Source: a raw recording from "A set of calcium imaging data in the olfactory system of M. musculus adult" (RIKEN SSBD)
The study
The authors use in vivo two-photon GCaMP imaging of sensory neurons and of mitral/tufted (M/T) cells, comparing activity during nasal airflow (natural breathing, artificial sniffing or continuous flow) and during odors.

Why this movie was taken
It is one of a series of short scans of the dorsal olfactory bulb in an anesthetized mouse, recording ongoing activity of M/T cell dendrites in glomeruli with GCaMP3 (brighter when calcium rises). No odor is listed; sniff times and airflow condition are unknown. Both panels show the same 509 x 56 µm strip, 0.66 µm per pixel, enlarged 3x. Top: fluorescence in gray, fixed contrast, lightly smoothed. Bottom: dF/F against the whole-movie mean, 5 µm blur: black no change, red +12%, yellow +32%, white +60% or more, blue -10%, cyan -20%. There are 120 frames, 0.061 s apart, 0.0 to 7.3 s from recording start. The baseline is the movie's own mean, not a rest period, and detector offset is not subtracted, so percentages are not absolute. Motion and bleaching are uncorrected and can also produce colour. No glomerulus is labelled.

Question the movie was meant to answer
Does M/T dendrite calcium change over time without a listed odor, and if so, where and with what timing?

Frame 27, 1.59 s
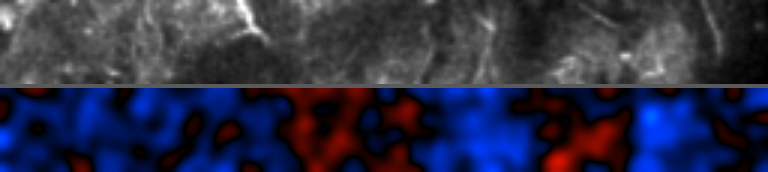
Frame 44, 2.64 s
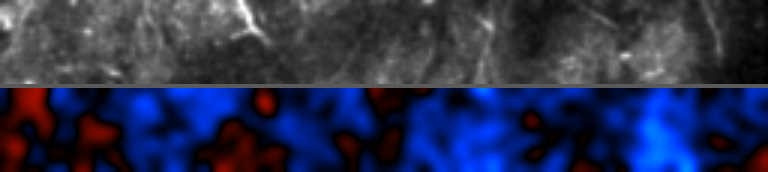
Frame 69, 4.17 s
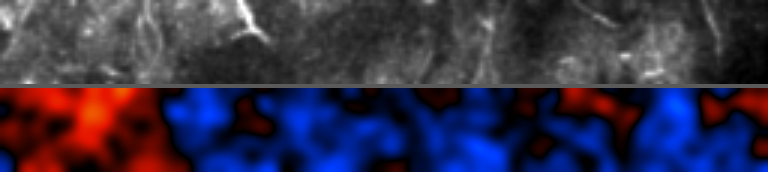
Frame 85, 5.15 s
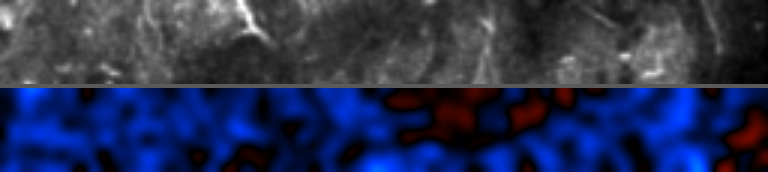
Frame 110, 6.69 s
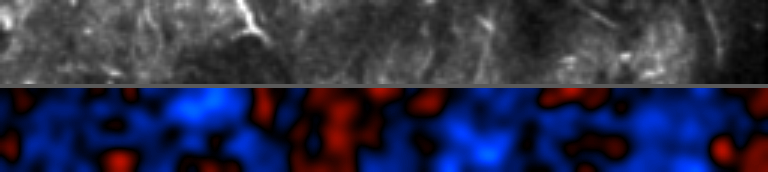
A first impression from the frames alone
Neighbouring M/T territories keep a fixed order within each 0.37 s cycle. Seen in frames: mid-strip is already raised while the compact tuft is low (1.23, 2.27, 5.58 s), and the upright-process neuropil peaks with the tuft or just after it (4.78, 6.87 s). The earlier measurements put these offsets at about 75 ms lead and 45 ms lag, in every quarter of the recording. Established: breathing paces M/T cells without odor, and tufted and mitral cells prefer different sniff phases. Inference: each glomerulus may have its own airflow phase, set by receptor input, nasal position, inhibition or cell mix. One rigid movement would not give such stable differences in timing.

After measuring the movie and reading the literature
Neighbouring smell-bulb patches pulse at staggered, fixed times
With no odor listed, three patches of output-cell dendrites in one short recording from an anesthetized mouse's olfactory bulb brighten about 2.7 times a second, probably with breathing, and keep the same order in 19 of 20 cycle-length blocks, which is expected from earlier work on breathing-locked bulb activity.

Three tests that would decide the cause cannot be run: there is no respiration trace, no calcium-insensitive control, and no second scan of this field.

What is seen is clear in one movie. Dendritic neuropil of the dorsal olfactory bulb brightens and dims at 2.73 Hz with no odor listed, a normal breathing rate. In unfiltered blocks of one cycle, using the same scan rows everywhere, the mid-strip precedes the compact tuft and the upright-process neuropil follows it in 19 of 20 blocks. The mean lead is 72-84 ms and the mean lag 41-46 ms, depending on method. "Fixed" holds for order more than for exact time: single-cycle lags scatter by 25-33 ms.

Not every patch differs. Of five compared with the tuft, two have large stable lags; the upper-left one is nearly in phase, the tuft's neighbour is unsteady, and the far-left one has hardly any rhythm.

Could processing have made it? Mean-referenced percentages and blurring cannot shift phase, and filtering is excluded by the unfiltered fit. Averaging over a patch could mix cells of different phase. Line-by-line scanning does create false lags between rows, under about 25 ms, and explains the gradient inside the tuft; it cannot explain the same-row result. Matched surrogates give at most 0.07 of power off one phase axis against 0.31 here. In-plane movement of 0.07 um exists at the rhythm, but removing it changes nothing. A fitted defocus term shows no peak, without a positive control, so axial movement remains open.

In the other movies the rhythm is present in 3 of 3. Phase differences beyond scan delay pass the matched test in 2 of 3: clearly in 21, modestly in 03, and not in 83.

The interpretation is partly supported. Territory-specific phase is shown for these patches. Breathing and calcium are inferred. That each territory is a glomerulus, and that receptor input, nasal position, inhibition or cell mix sets its phase, is untested. Amplitude correlations between patches are mixed and decide nothing.

The nearest paper I opened, PMC7378796, already reports odor-free sniff-locking with distributed phases and a mitral/tufted difference. PMC8059884 reports glomerular latency differences at natural breathing, with odor. Only the dendritic map of neighbouring territories is left, and the probable source, Iwata and colleagues 2017, whose title names mechanosensory phase coding, could not be read. I expect that Figure 2D shows this or its close equivalent. The finding is real in this movie and ordinary.

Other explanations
1) Tissue movement or focus change with breathing, about 12%. For: real 0.07 um in-plane movement at the rhythm. Against: removing it changes nothing, and simulated uniform brightening plus rigid movement gives lags within 1 ms; a fitted defocus term has no peak at the rhythm (0.9x noise), but that proxy had no positive control, so axial or non-rigid movement is not excluded.
2) Line-scan delay: under 2% for mid and upright, since the order remains when all patches use the same rows. It may explain much of the phase spread in movie 83.
3) Blood-volume or heartbeat modulation, about 4%. No vessel analysis or test was made; the frequency suits breathing better than heartbeat (established knowledge).
4) Noise or filter ringing, under 1%: common-phase surrogates reach at most 0.003 in any movie, and unfiltered blocks keep the order.
5) Among neural causes, mitral/tufted mixture, receptor input, nasal position and inhibition are all untested; PMC7378796 shows that cell type alone can give phase differences.

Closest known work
Nearest opened: PMC7378796: two-photon GCaMP6f without odor in anesthetized and awake mice. Baseline sniff-locking of sensory terminals in glomeruli, tufted and mitral cells with distributed preferred phases, and the two cell types separable by phase. Same: odor-free rhythm and phase diversity. Differs: M/T somata, respiration recorded; no map of neighbouring M/T dendrite territories in the passages read. Left as new: only that spatial map in dendrites, which the unread source paper may already show.
PMC6597857 (passages): clean-air inhalation excites or suppresses a minority of tufted cells at 0.25 Hz artificial inhalation.
PMC8059884 (passages): glomerular glutamate input on M/T dendrites, sinusoidal at natural breathing with consistent latency differences over 127 ms; but with odor and a glutamate sensor.
PMC13116878 (passages): stable glomerulus-specific basal map, partly airflow-driven; levels, not phases.
PMC3610170 (passages): sniff-locked odor responses; no odor-free phase map seen.
Iwata 2017 Neuron: not in PMC, not opened.

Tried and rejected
In-plane motion: removed, lags unchanged. In-plane plus defocus removed: order still 19/20; no positive control for defocus. Line-scan delay: rejected for mid and upright by using the same rows, not rejected for the map of movie 83. Common-phase noise: rejected. My earlier use of 18/18 filtered blocks was replaced by unfiltered blocks, which show larger jitter. Independent amplitudes as evidence against motion: dropped, correlations run from -0.57 to 0.78. A remark that patches do not follow vessels: dropped, never measured. Off-rhythm odd/even reproducibility is lower than at the rhythm in every movie but reaches 0.76 in movie 83. Time-shifted phase locking is 0.70-0.74 in the median and up to 0.86 at the 95th percentile, against 0.96-1.00 observed, so it was not used as proof.

